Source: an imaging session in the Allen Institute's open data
# A visual cortex neuron that stops bursting when a film is shuffled, while its synapses keep reporting

One neuron near the top of a mouse's primary visual cortex produced 71 bursts of activity during fifteen minutes of a black-and-white film. During nearly the same length of shuffled film it produced two. Yet the shuffled film was reaching the cell: 41 of the 50 visually responsive inputs watched on its dendrites still followed it from one showing to the next.

This session recorded both sides of that transformation, the glutamate arriving at individual synaptic sites and the calcium signal of the cell body. The inputs turn out to be a mixed crowd. They prefer every direction of motion, and sites a few micrometres apart have almost nothing in common. One is switched off by gratings, and another switches on when the mouse stops running. From this busy background the neuron picks out a few repeatable moments.

## The cell and the experiment

Pyramidal neurons in layer 2/3 receive thousands of excitatory synapses, mostly on dendritic spines. Their basal dendrites spread around the cell body and are thought to collect mainly local and feedforward input. Their apical dendrites climb towards the surface, where feedback from other areas also arrives. The cell must reduce all of this to one train of spikes.

The neuron studied here had spiny dendrites and a cell body about 111 µm deep, so it was very probably a pyramidal cell of upper layer 2/3. It carried a red calcium indicator, RCaMP3, and a fast green glutamate indicator, iGluSnFR4f, from a family sensitive enough to detect single vesicles in the living brain (Nature Methods 2025, PMC12904790). Two depths were imaged together, up to about 200 times a second. Branches level with the cell body are called basal here, and those at 63 µm apical, on the basis of depth alone.

Of 62 candidate glutamate sites, ten had no dependable visual response and two appeared to duplicate a neighbour. That left 25 basal and 25 apical sites, a small sample biased towards active synapses. Signal sizes are percentages above resting fluorescence. A calcium "event" is a sharp rise in the cell body, probably a burst of spikes; single spikes could be missed.

The mouse, a 14-week-old male head-fixed on a running wheel, watched for 64 minutes with no task. It saw three clips from *Touch of Evil*, shuffled versions of those clips, and five minutes of "zebra noise", a synthetic film of shifting stripes drawn smaller than the clips. Each appeared five times, interleaved with drifting gratings in eight directions. The films themselves were not available for inspection, and shuffling is taken to mean reordered frames. Responses lined up with the films to within 16 ms across showings. The mouse ran 88% of the time, so this is largely a portrait of cortex during locomotion.

## 1. Shuffling removes nearly all of the detectable output

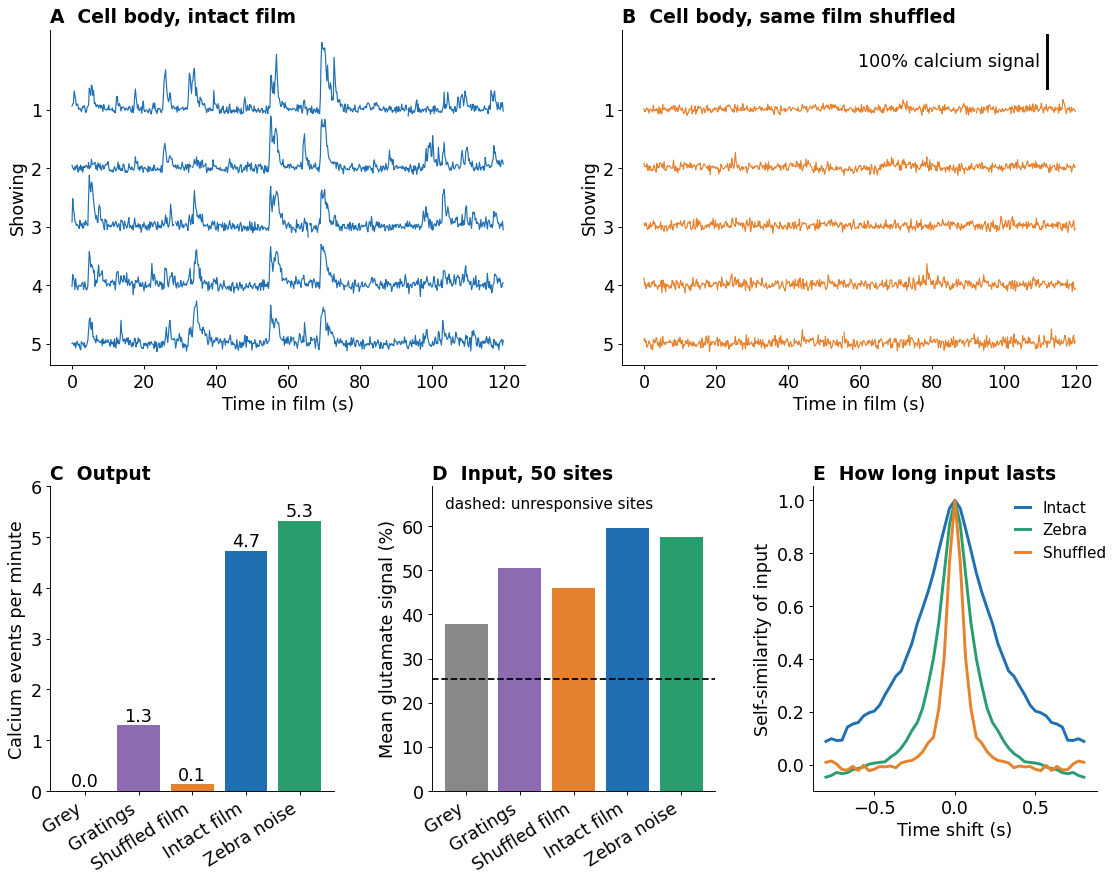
The cell body produced 4.7 events per minute during intact film and 0.14 during shuffled film (panels A to C). Zebra noise drove 5.3 per minute and gratings 1.3. Four minutes of grey screen, mostly one-second gaps, gave none. Thirteen of the 15 intact showings evoked at least one event, against two of the 15 shuffled ones. The longest clip supplied 55 of the 71 events, but all three clips lost their effect when shuffled.

The difference survived a looser definition of an event, with 83 against 9. It also appeared without any threshold: the mean calcium signal was 6.6% during intact film, 1.9% during shuffled film and 1.4% on grey. The mouse averaged 41 cm/s during both kinds of film. The effect held in the first half of the session (39 events against 1) and in the second (32 against 1).

Zebra noise contains no objects or scenes, and it worked as well as the film. The neuron therefore does not need natural content. In both effective stimuli a pattern persists and changes smoothly, so a need for sustained or coherently moving features is the simplest reading. Those properties are not sufficient, since gratings have both and drove the cell weakly.

## 2. The synapses still follow the shuffled film, in brief pulses

Shuffling changed the input much less than the output (panel D). The mean glutamate signal fell from 60% to 46%, a drop of about a quarter, half of it at just four sites. Part of that signal is noise, and measured above the level of unresponsive sites the drop was 40%. Counting only the excess over a grey screen, it was about 60%. The event rate fell by 97%.

Forty-five sites followed the intact film repeatably and 41 followed the shuffled one. Their fidelity halved, with the median correlation between showings falling from 0.19 to 0.09. Sites that were busy during the intact film stayed the busy ones (rank correlation 0.88), so shuffling did not recruit a different set of inputs.

The clearest change was in duration, as expected when the picture jumps at every frame (panel E). The repeatable fluctuations at a site were about 500 ms wide during intact film, 220 ms during zebra noise and 120 ms during shuffled film, measured as the width of their correlation with themselves over time. All 40 sites that followed both versions became briefer. Strong collective surges almost disappeared. A level that the summed input exceeded for 10% of the intact film was exceeded for at most 1.4% of the shuffled film.

A spike threshold could amplify these changes. Long bouts of release can overlap and carry the membrane to threshold, while short, scattered pulses leak away first. Part of the filtering has evidently happened upstream, since the inputs arrive already weakened.

The sampled input does not establish this explanation. If the cell had responded to a given level of that input as it did during intact film and zebra noise, it would have produced roughly 45 to 60 events during shuffled film, whether the input was summed over 50 ms or a full second. The same rule predicts about 20 events during gratings, where there were seven, and about ten on grey, where there were none. These 50 sites are thus a poor guide to the output in general. What is missing could be the thousands of unseen excitatory synapses, or inhibition, which a glutamate indicator cannot see.

## 3. Rare, precisely timed output rides on a small rise in the sampled input

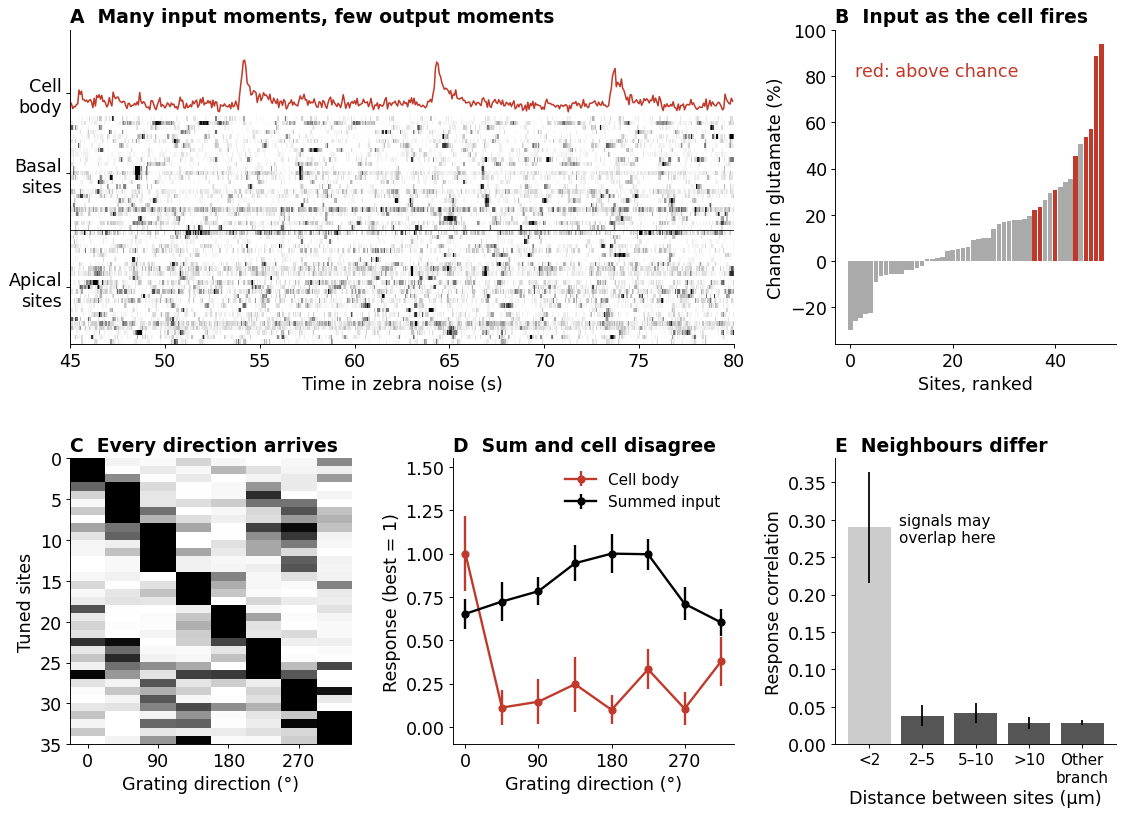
At almost any moment of zebra noise some synapses were active, while the cell body responded only now and then (panel A). A typical event raised its fluorescence by 40 to 50%, the largest by about 140%, and the average event fell to half in under half a second.

These events belonged to particular moments. Of 204 events during intact film and zebra noise, 69% recurred within a quarter of a second of the same point in another showing, against 16% by chance. Matching events differed in timing by a median of 39 ms. The best 5% of film and noise moments, chosen on some showings and measured on others, held 33% of the cell's calcium signal. The same measure was 15% for a typical synaptic site and 7% for the summed input, although the noise in the glutamate signals exaggerates this contrast.

In the 200 ms around the start of an event, summed glutamate was 12% above its usual level, or about 20% once noise is discounted. The rise was uneven (panel B). Eight sites were clearly more active then, where chance would give none or one, and two apical sites nearly doubled their signal. The plain sum ranked an event moment above an ordinary moment 67% of the time, with 50% being chance. Giving each site its own weight raised this to 77% on stretches of film held out for testing. Weights learned from zebra noise carried over to the film and the reverse, at 67% and 73%.

The neuron probably fires when a subset of inputs sharing its preference become active together. These measurements do not show that the eight sites cause the firing. They may simply respond to the same features as the synapses that do.

## 4. Sharply tuned inputs cover every direction and are not sorted along the branch

Gratings revealed direction-dependent responses at 35 of the 50 sites, 19 basal and 16 apical. Their orientation selectivity was high, with a median of 0.86 on a scale where 1 means the perpendicular grating adds nothing to the grey-screen level. Thirteen responded at least three times as much to one direction as to its opposite. Twenty-four pulsed strongly in step with the passing bars, as cortical simple cells do. Each of the eight directions was the favourite of three to six sites (panel C).

The cell body had a weak but dependable preference of its own, with a 4.3% response to one direction and at most 1.6% to the others. The summed input did not predict it (panel D). The cell's best direction drew only 65% of the largest summed response. The sum's lean towards the opposite direction came largely from one very strong site, but even without that site it did not favour the cell's direction. Full-screen gratings may suit this cell poorly, since large stimuli suppress most neurons in this area, though less so during running (Current Biology 2013, PMC3661981).

The inputs also disagreed about the films. Sixteen sites were consistently more active during zebra noise than during intact film, by up to 2.8-fold, and ten showed the reverse. The repeatable responses of two sites correlated on average at only 0.03. Sites 2 to 5 µm apart on one branch were no more alike, at 0.04 (panel E), and their preferred orientations differed by 45°, as random pairs would. Only sites closer than 2 µm were more alike on average, at 0.29. At that distance shared light or spreading glutamate can mimic real clustering.

Apical sites carried detailed visual signals too, perhaps slightly later. Pooled basal input reached half its peak about 75 ms after a grating appeared, and apical input at about 120 ms, but sites varied too much for this gap to be certain. Between typical single sites it was about 20 to 40 ms, and during films and noise 0 to 22 ms. Timing alone cannot say whether either level receives feedback.

Diverse input to a selective neuron is known from several species (discussed in Frontiers in Synaptic Neuroscience 2022, PMC9360921). Here it suggests that neighbouring spines sample different, already selective neurons. The cell's own preference probably depends on synaptic strengths and inhibition, neither of which a count of glutamate signals reveals.

## 5. One synapse is silenced by gratings, and two pulse when a grating ends

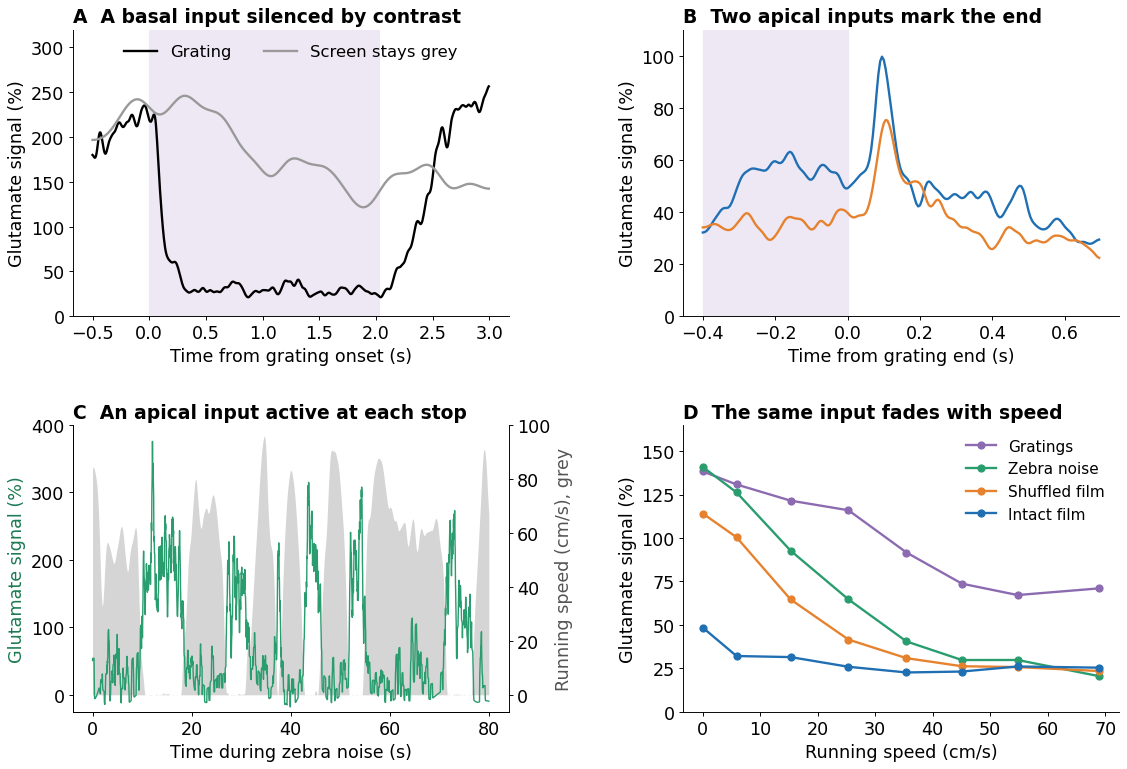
One basal site worked in reverse (panel A). Its signal stood at about 210% on the grey screen between gratings and fell to 29% during them, close to the level of unresponsive sites. It dropped on 155 of 159 usable trials and for all eight directions. Suppression was half complete in 105 ms, and recovery half complete about 410 ms after the grating ended. Part of the high level may be a rebound: it sagged when the screen stayed grey, and was only about half as high before the session's first stimulus. The site stayed low through zebra noise and most of the films, but came on again, to over 100%, during particular passages of intact film.

The mouse tended to speed up during gratings and slow down on grey, so behaviour is a real rival explanation. However, the site shut off whether the animal accelerated or slowed on a given trial. Four other sites dipped during gratings. One lay close enough to be picking up the same signal, and the other three were suppressed by only some directions.

Neurons that are "suppressed by contrast" have long been reported as 1 to 5% of cells in the visual system, and in this cortical area inhibitory VIP cells are a major source (eLife 2020, PMC7591255). This signal was glutamate, so it indicates an excitatory route by which the same message reaches a pyramidal dendrite. A thalamic axon or an unusual cortical neuron could supply it. Although it was the most active site on a grey screen, the cell body produced no events then.

Two apical sites gave a short pulse when a grating disappeared (panel B). It peaked about 100 ms after the end, lasted about 60 ms and reached twice the preceding level. Blank trials ended without it, and the cell body showed no such response. These are not general signals that a pattern has ended. The pulse followed some directions and not others, and one of the sites responded far more strongly to parts of the intact film. A response to the final change in local brightness, or rebound from inhibition in the presynaptic cells, could produce it.

## 6. One apical synapse switches on when the mouse stops

Running usually strengthens responses in visual cortex (Current Biology 2013, PMC3661981). Here its overall effect was small. At matched moments of the films and noise, 15 sites were more active during running and three less. The summed signal rose by 9%, but unresponsive sites rose by a similar proportion, so this may be tissue movement or diffuse glutamate. The cell body gave mixed evidence from only 18 events during stillness. Its rate during zebra noise was 1.7 per minute when still and 6.1 when running, but during intact film 7.3 when still and 4.4 when running.

One apical site stood far apart (panels C and D). Its signal rose on 66 of 67 stops lasting over two seconds. During zebra noise it averaged 141% when the mouse was still and 38% when it ran, declining smoothly with speed. It was also visual, responding to gratings with a steady, orientation-tuned signal. Stopping raised it greatly during zebra noise and shuffled film, and much less during intact film. Yet it barely tracked the moment-to-moment content of any of them. It also roughly tripled during the 12 seconds of stillness in front of a grey screen, so it seems not to need a moving picture.

A shift in focus is an unlikely cause. Of two sites about 3.5 µm away, one did not change with running and the other changed in the opposite direction. The site's dependence on the stimulus argues the same way.

This input behaves as if visual drive adds to a background activity and the animal's own speed subtracts from both. Such a signal could help flag movement in the world that the mouse did not cause. That interpretation is a guess from one synapse. The pictures were never coupled to the wheel, and arousal or eye position, which were not measured here, could also change at each stop.

## 7. The calcium response to zebra noise faded over the hour

Across the five showings of zebra noise the cell produced 41, 34, 27, 19 and 12 events. Its repeatable calcium response ended at 28% of its starting size. The median synaptic site kept 84% of its own response. The cell's response to the long intact clip held up better, ending at 71%.

The dull explanation is strong here. The cell body's resting fluorescence fell to about 45% of its initial value in both colours, so bleaching or a slow change of focus probably made events harder to see. The synaptic sites dimmed by only about a fifth, so input and output cannot be fairly compared. A uniform loss of sensitivity would not easily explain why zebra responses faded more than the interleaved film responses. Adaptation to a long, repeated stimulus may contribute, but this session cannot establish it.

## What this neuron shows

In this one cell, weaker and briefer excitation went with a nearly complete loss of detectable output. Its dendrites received much that its bursts did not express: every direction of motion, the flicker of a shuffled film, the emptiness of the screen and the animal's pauses. A threshold acting on sustained, coincident input is a plausible basis for that selection, but the sampled excitation did not predict the loss of bursts. That leaves a large role open for unseen synapses and inhibition, and other neurons will have to show how general the pattern is.

